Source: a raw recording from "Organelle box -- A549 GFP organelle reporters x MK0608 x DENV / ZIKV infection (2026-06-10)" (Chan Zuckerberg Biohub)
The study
Live A549 human lung adenocarcinoma cells carry one GFP organelle marker and one mCherry virus reporter, and are filmed with or without dengue or Zika virus, in DMSO or MK-0608, a chemical inhibitor of viral genome replication. With this marker, the conditions are uninfected or Zika-infected, each with DMSO or 30 uM MK-0608.

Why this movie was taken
It is one of nine fields of the uninfected vehicle control; nobody chose it for what it shows. Top left: GFP-TOMM20 (mitochondrial outer membrane), maximum projection that may not span the cells' whole depth. Top right: label-free phase, one plane. Bottom left: mCherry pAL17, a ZIKV translocation sensor; from general knowledge, such sensors are anchored in the endoplasmic reticulum and move into the nucleus once cut by viral protease. Bottom right: merge, GFP green, mCherry magenta. Spinning-disk confocal, 0.352 µm per pixel; four frames at 0, 6, 12 and 18 h after the first. Fluorescence is reduced in size, with gamma 0.7 and fixed contrast; the brightest parts can saturate. Bleaching, drift and focus are uncorrected. Cells can move, divide or detach unseen between frames.

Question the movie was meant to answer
Without virus or inhibitor, how do the mitochondrial marker, the sensor and the cells look over 18 h, and does anything change?

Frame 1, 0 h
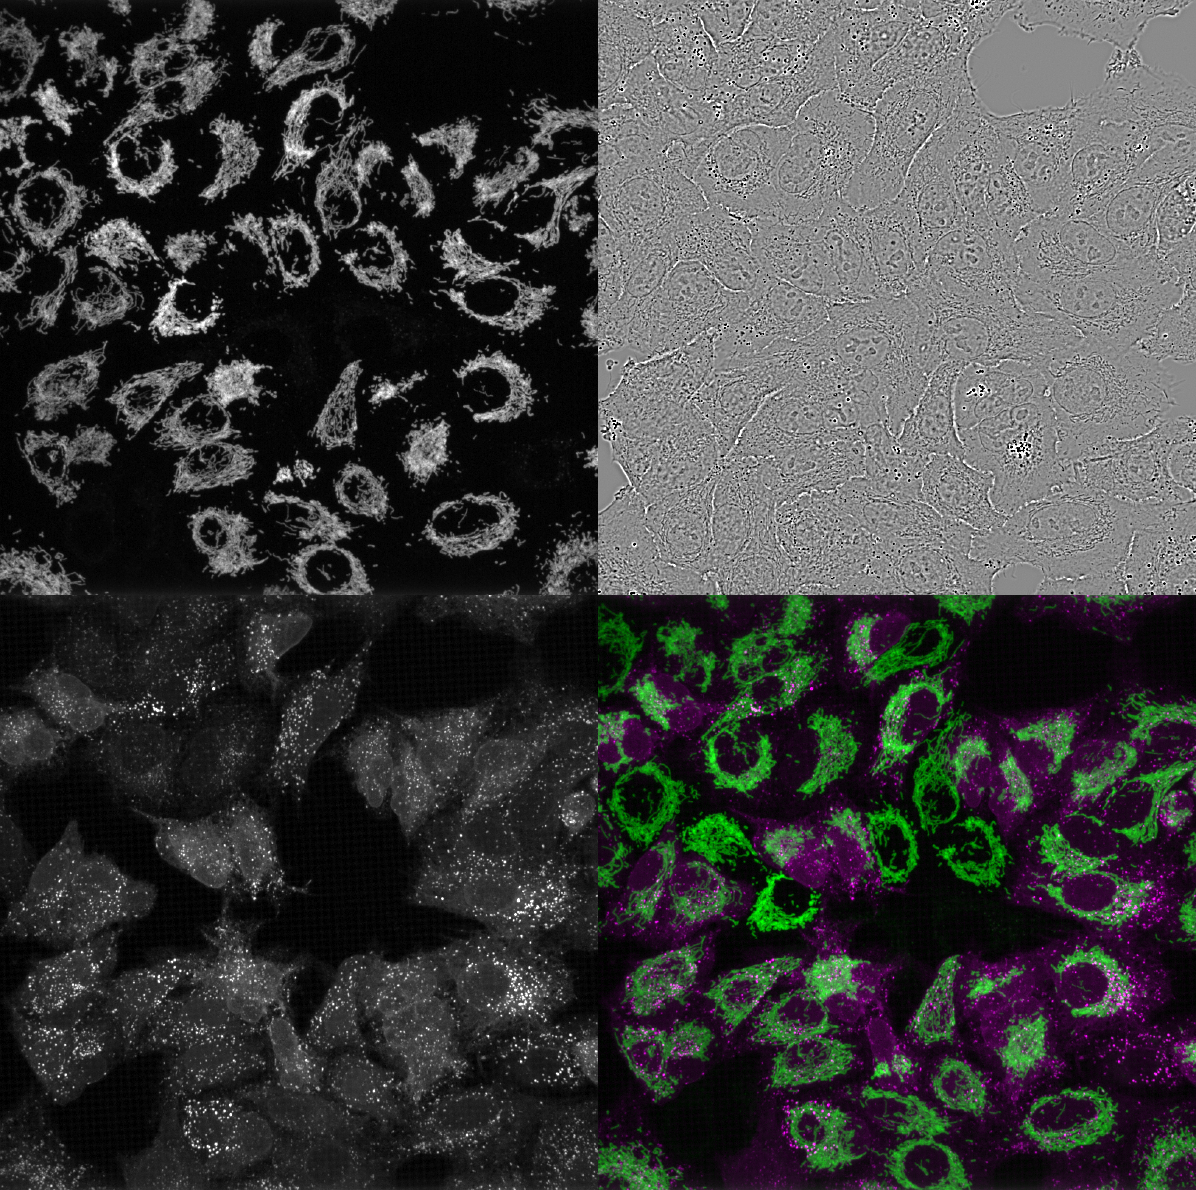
These A549 cells form a nearly confluent epithelial sheet, with bare gaps at several edges of the field, and nothing here suggests acute stress. TOMM20 is a receptor subunit of the outer-membrane import complex, so its GFP tag outlines mitochondria, whose shape reflects the balance of fusion and fission and their transport along microtubules. Most labelled cells keep a dense network of threads around the nucleus or to one side of it, with short pieces toward the periphery. The few threads over nuclei probably lie above or below them in the projection. A few cells have compact, brighter mitochondrial clumps, and some cells visible in phase have almost no GFP, so expression is uneven.

The sensor should stay tethered to the endoplasmic reticulum until viral protease cuts it and its mCherry part enters the nucleus. A thin brighter rim around some nuclei fits this, because the nuclear envelope is continuous with the endoplasmic reticulum. With no virus, this field gives the baseline for that readout. Sensor levels vary widely between cells, with diffuse signal plus bright cytoplasmic puncta, possibly lysosomes, where mCherry keeps fluorescing (PMC3931630), or aggregates. Several nuclei carry an even signal, from about 0.6 to 1.6 times the surrounding level in a dozen cells, but none stands out as strongly filled, so modest nuclear mCherry alone cannot indicate infection. The next 18 h will test whether mitochondria, sensor and sheet hold this state as cells move and grow.

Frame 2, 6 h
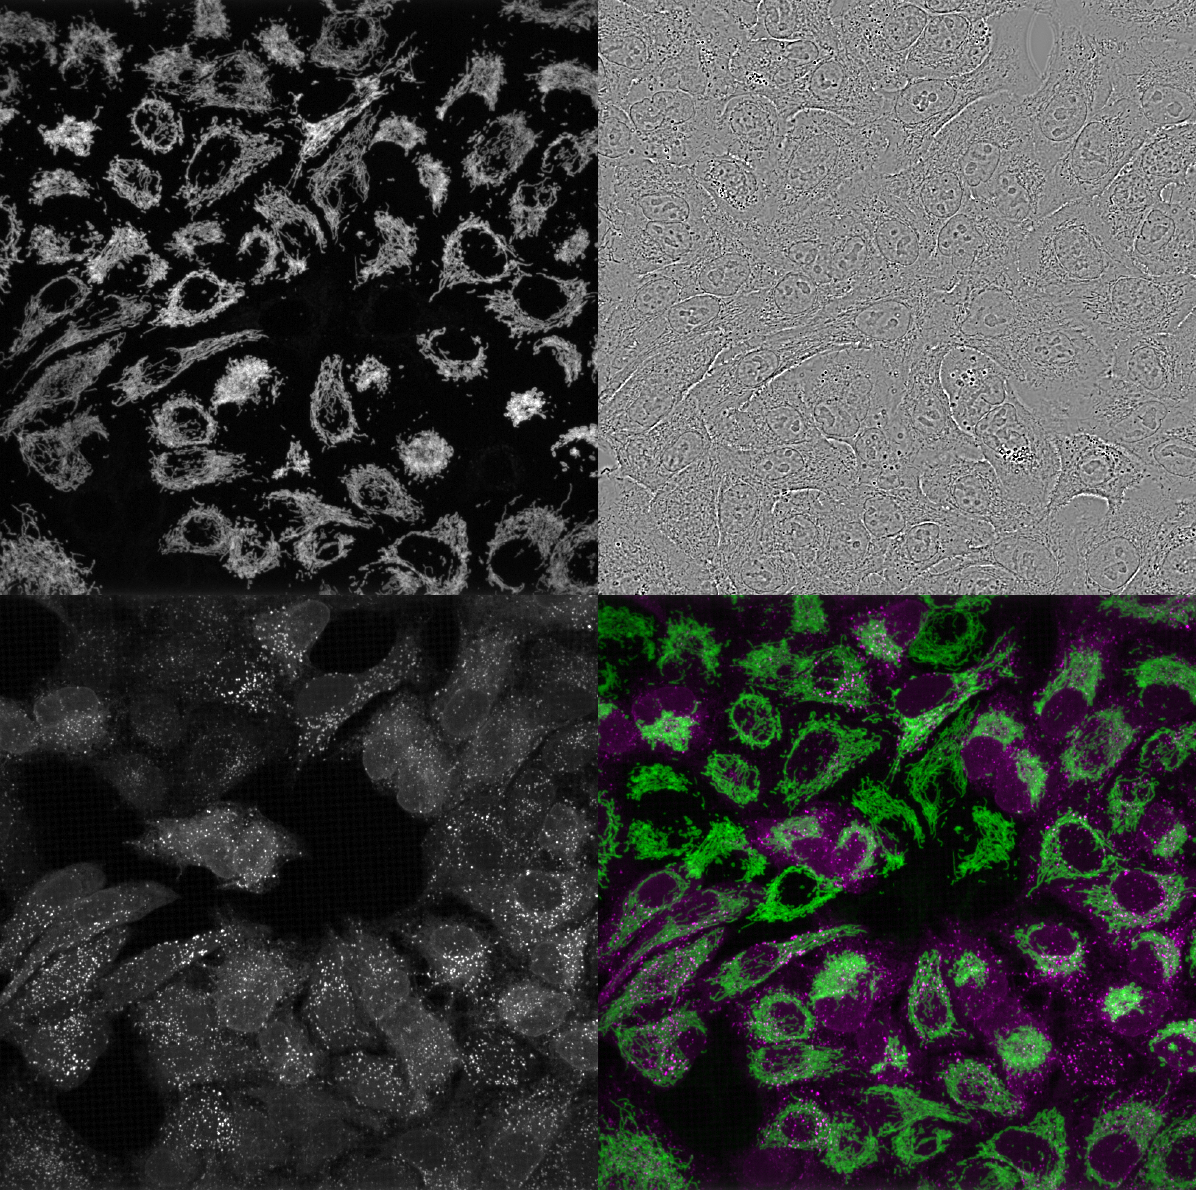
The sheet is still active and is closing its open spaces: neighbouring cells have spread or crawled into the gaps, cutting bare area from about 2,000 to at most 550 µm² and leaving only a small opening. Thin, organelle-poor cell margins now flank that opening, as expected of lamellipodia from cells freed of contact on one side, though division may also have added area, and six-hour steps cannot separate the two. Several cells on the opposite side of the field now lie stretched in parallel, with TOMM20 threads running along their long axes, as expected if mitochondria follow microtubules that realign with cell shape.

Most cells keep threadlike perinuclear networks, so there is no sheet-wide fragmentation. Several cells, more than at 0 h, now have compact clumps of short, densely packed mitochondria, possibly from local stress, recent division or a smaller footprint.

The sensor remains diffuse and punctate, with a rim still visible around some nuclei. Some nuclei match or slightly exceed their surrounding cytoplasm, which without virus cannot be viral cleavage and may reflect free mCherry fragments or out-of-focus cytoplasm. This reinforces the caution about weak nuclear signal.

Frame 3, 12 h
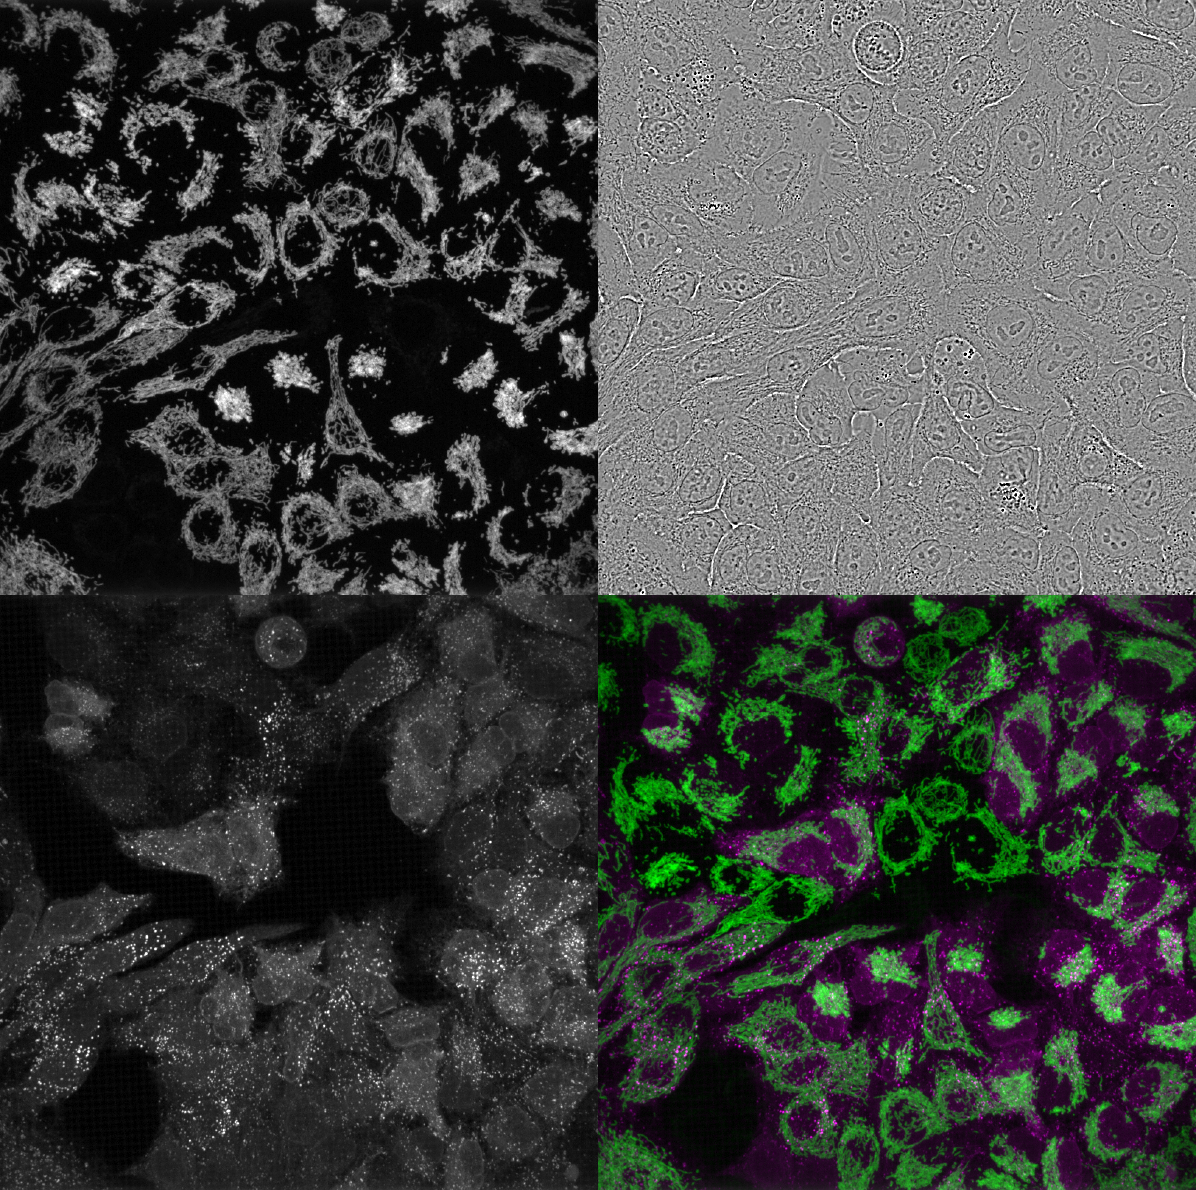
The sheet has shifted from filling space to rearranging and probably proliferating: its opening is almost sealed, and one sensor-bright cell near that edge has rounded up, with TOMM20 in a partial ring. Its sensor spreads through the body but leaves a dark central patch, at about 0.4 of the cell's typical level, where condensed chromosomes could exclude it. This is probably mitotic rounding, in which cortical tension rises and the nuclear envelope breaks down, though without a DNA marker early death remains possible. Elsewhere, two small adjoining cells with similar sensor levels and a straight shared border could be recent daughters, although two sensor-bright neighbours already lay there at 6 h.

An oval cell near the middle has drawn out into a triangle with a long process, having been tapered at 0 h too, so its shape is reversible. Threadlike mitochondria now extend into the process, consistent with transport along realigned microtubules or with simply being carried by the changing shape. The stretched cells remain parallel. Compact mitochondrial clumps persist in several cells; crowding or recent division may explain them. Most networks stay threadlike.

Sensor puncta and faint nuclear signal persist. A rounded cell with mCherry through its body could be mistaken for a filled nucleus, but the dark centre here distinguishes it from nuclear translocation.

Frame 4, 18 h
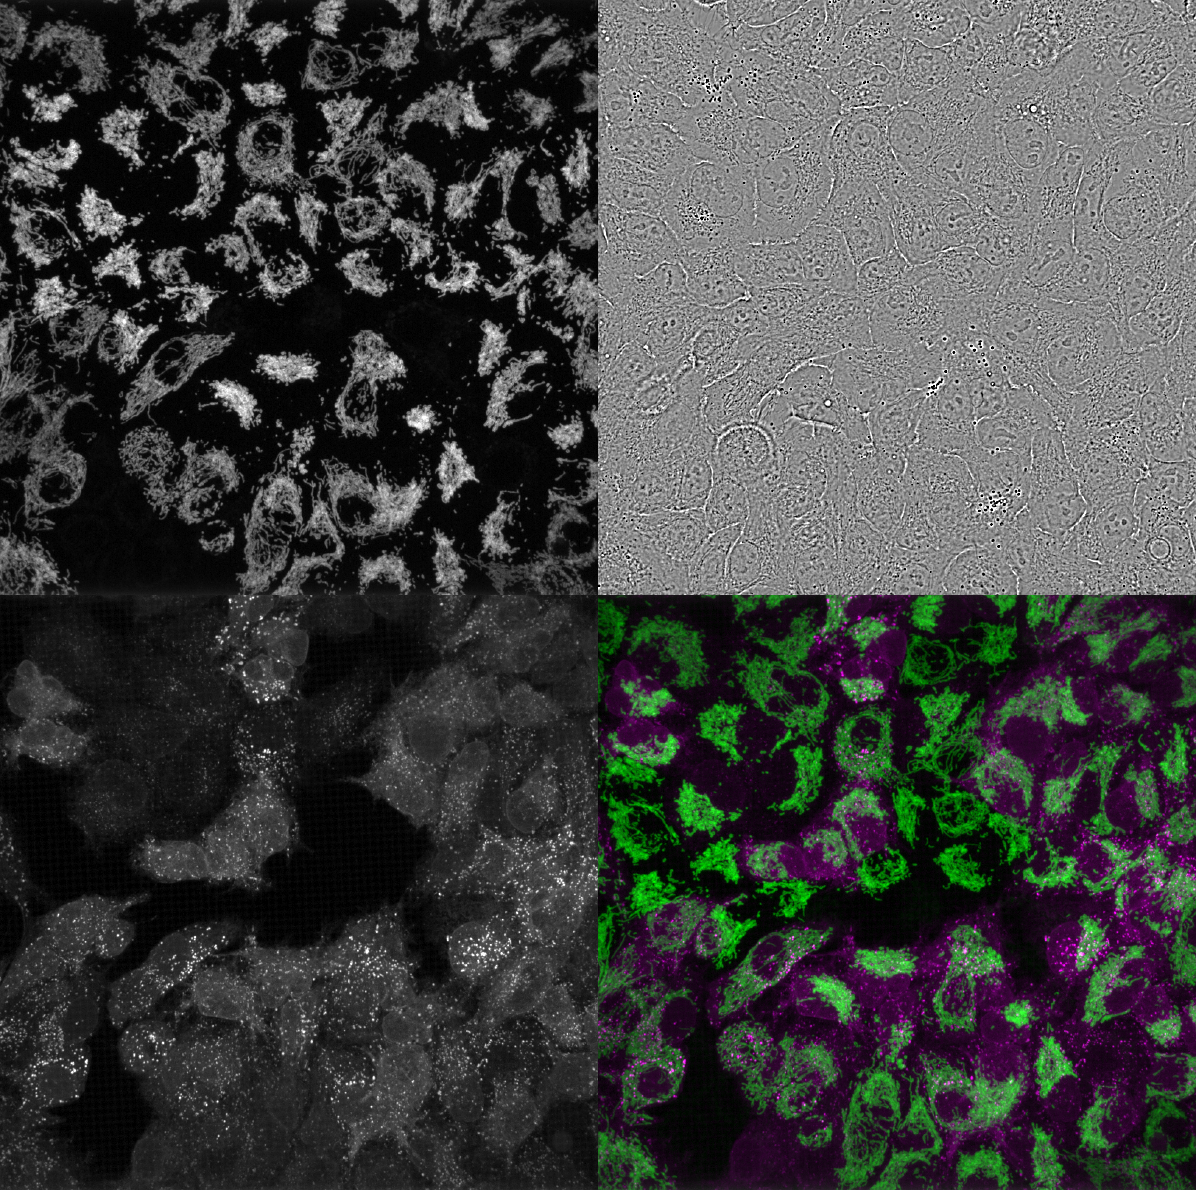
The sheet keeps remodelling and growing denser as it becomes confluent. Where the sensor-bright cell had rounded at 12 h, beside sensor-poor neighbours, two sensor-bright cells now lie side by side, each with its own compact mitochondrial clump and dark granules like those in the rounded cell. They are probably its daughters, which favours mitosis over death, though the division itself was not filmed. The earlier straight-bordered pair has shifted slightly apart, which adds little to its case.

Near the remaining spindle-shaped cell, another cell has rounded, with short mitochondria scattered throughout and a small sensor-poor centre, as in mitosis, when CDK1-cyclin B phosphorylates Drp1 and promotes its recruitment to mitochondria (PMC8595210); without a DNA marker this remains a guess. The stretched, parallel cells have largely broken ranks: the spindle keeps lengthwise TOMM20 threads, but its neighbours are now rounder, so their alignment was temporary. The triangular cell's long process is no longer distinct, either retracted or overlapped by a neighbour's mitochondria.

Compact mitochondrial networks are more common again, probably because division and crowding shrink each cell's footprint, though mild stress or a focus shift could contribute.

Sensor puncta persist, and several nuclei still match or modestly exceed their cytoplasm. After 18 h, this virus-free baseline includes changing mitochondrial shapes and weak nuclear mCherry, without sheet-wide collapse or widespread strong nuclear filling.

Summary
A549 cells form a motile, proliferating epithelial sheet in which mitochondria follow cell shape, while the sensor should stay tethered to the endoplasmic reticulum unless viral protease cuts it. At 0 h the sheet was nearly confluent, with bare gaps at several edges, mostly threadlike perinuclear TOMM20 networks, and diffuse and punctate sensor with a rim around some nuclei. By 6 h neighbours had largely closed the gaps, cells on one side lay stretched in parallel with lengthwise mitochondria, and compact mitochondrial clumps had become more common. At 12 h the opening was almost sealed, and one cell had rounded, its sensor leaving a dark central patch. By 18 h two similar sensor-bright cells lay in its place, probably its daughters, another cell had rounded, and the parallel alignment had mostly broken up. Threadlike networks remained alongside more compact clumps. A rough hand count of nuclei rises from about 60 to about 90, and the median footprint of separate mitochondrial networks falls from about 330 to 190 µm², as expected of a sheet growing denser. There was no widespread strong nuclear filling by the sensor.

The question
The movie answers this partly. Without virus or inhibitor, the sheet survives, moves, fills its space and probably divides (0 to 18 h). TOMM20 stays threadlike in many cells, but compact networks rise from 3 of 26 separate networks at 0 h to 9 of 29 at 6 h and 14 of 33 at 18 h, so mitochondrial shape is not a fixed baseline. The rise is not consistent in other vehicle fields: one shows it and one does not. The sensor shows no shift into nuclei: all frames have puncta, uneven expression and nuclei at roughly 0.6 to 1.6 times the surrounding level in about 20 cells at 0 and 18 h. Clearly filled nuclei chosen from a Zika-infected field at 18 h reach about 1.8 to 5 times. Weak nuclear signal therefore needs no virus. Average sensor and TOMM20 signals rise modestly as cells cover the field, while the brightest sensor puncta become fewer, which bleaching or focus could explain. Six-hour steps and no DNA marker leave individual divisions and deaths unproven.

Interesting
1. Mitochondria gather into compact clumps, often beside the nucleus, as the sheet fills. Two probable new daughters each hold such a clump, so recent division may add to the effect of crowding; mild stress or focus are alternatives. I am fairly sure of the increase in this field, unsure of the cause or how general it is. Plating at several densities, with full z-stacks, a nuclear marker and a membrane-potential dye, would separate these.

2. A small group of sensor-positive cells stays together among sensor-poor neighbours from 0 to 18 h, and TOMM20 levels vary independently. This may reflect related cells with heritable silencing or differing transgene expression. The patch is clear; its ancestry is a guess. Frequent imaging with a nuclear marker, or cloning the cells, would test it.

3. Some cells hold clusters of dense or vacuole-like granules in phase, most clearly two neighbouring cells that can probably be followed from 0 to 18 h, with granules lying within compact TOMM20 clumps. A549 cells are alveolar type II-like, so these may be lipid droplets, lamellar bodies or swollen lysosomes. Their presence is certain, their identity is not. BODIPY, LysoTracker and ABCA3 staining would distinguish them, and could show whether any overlap the sensor puncta.

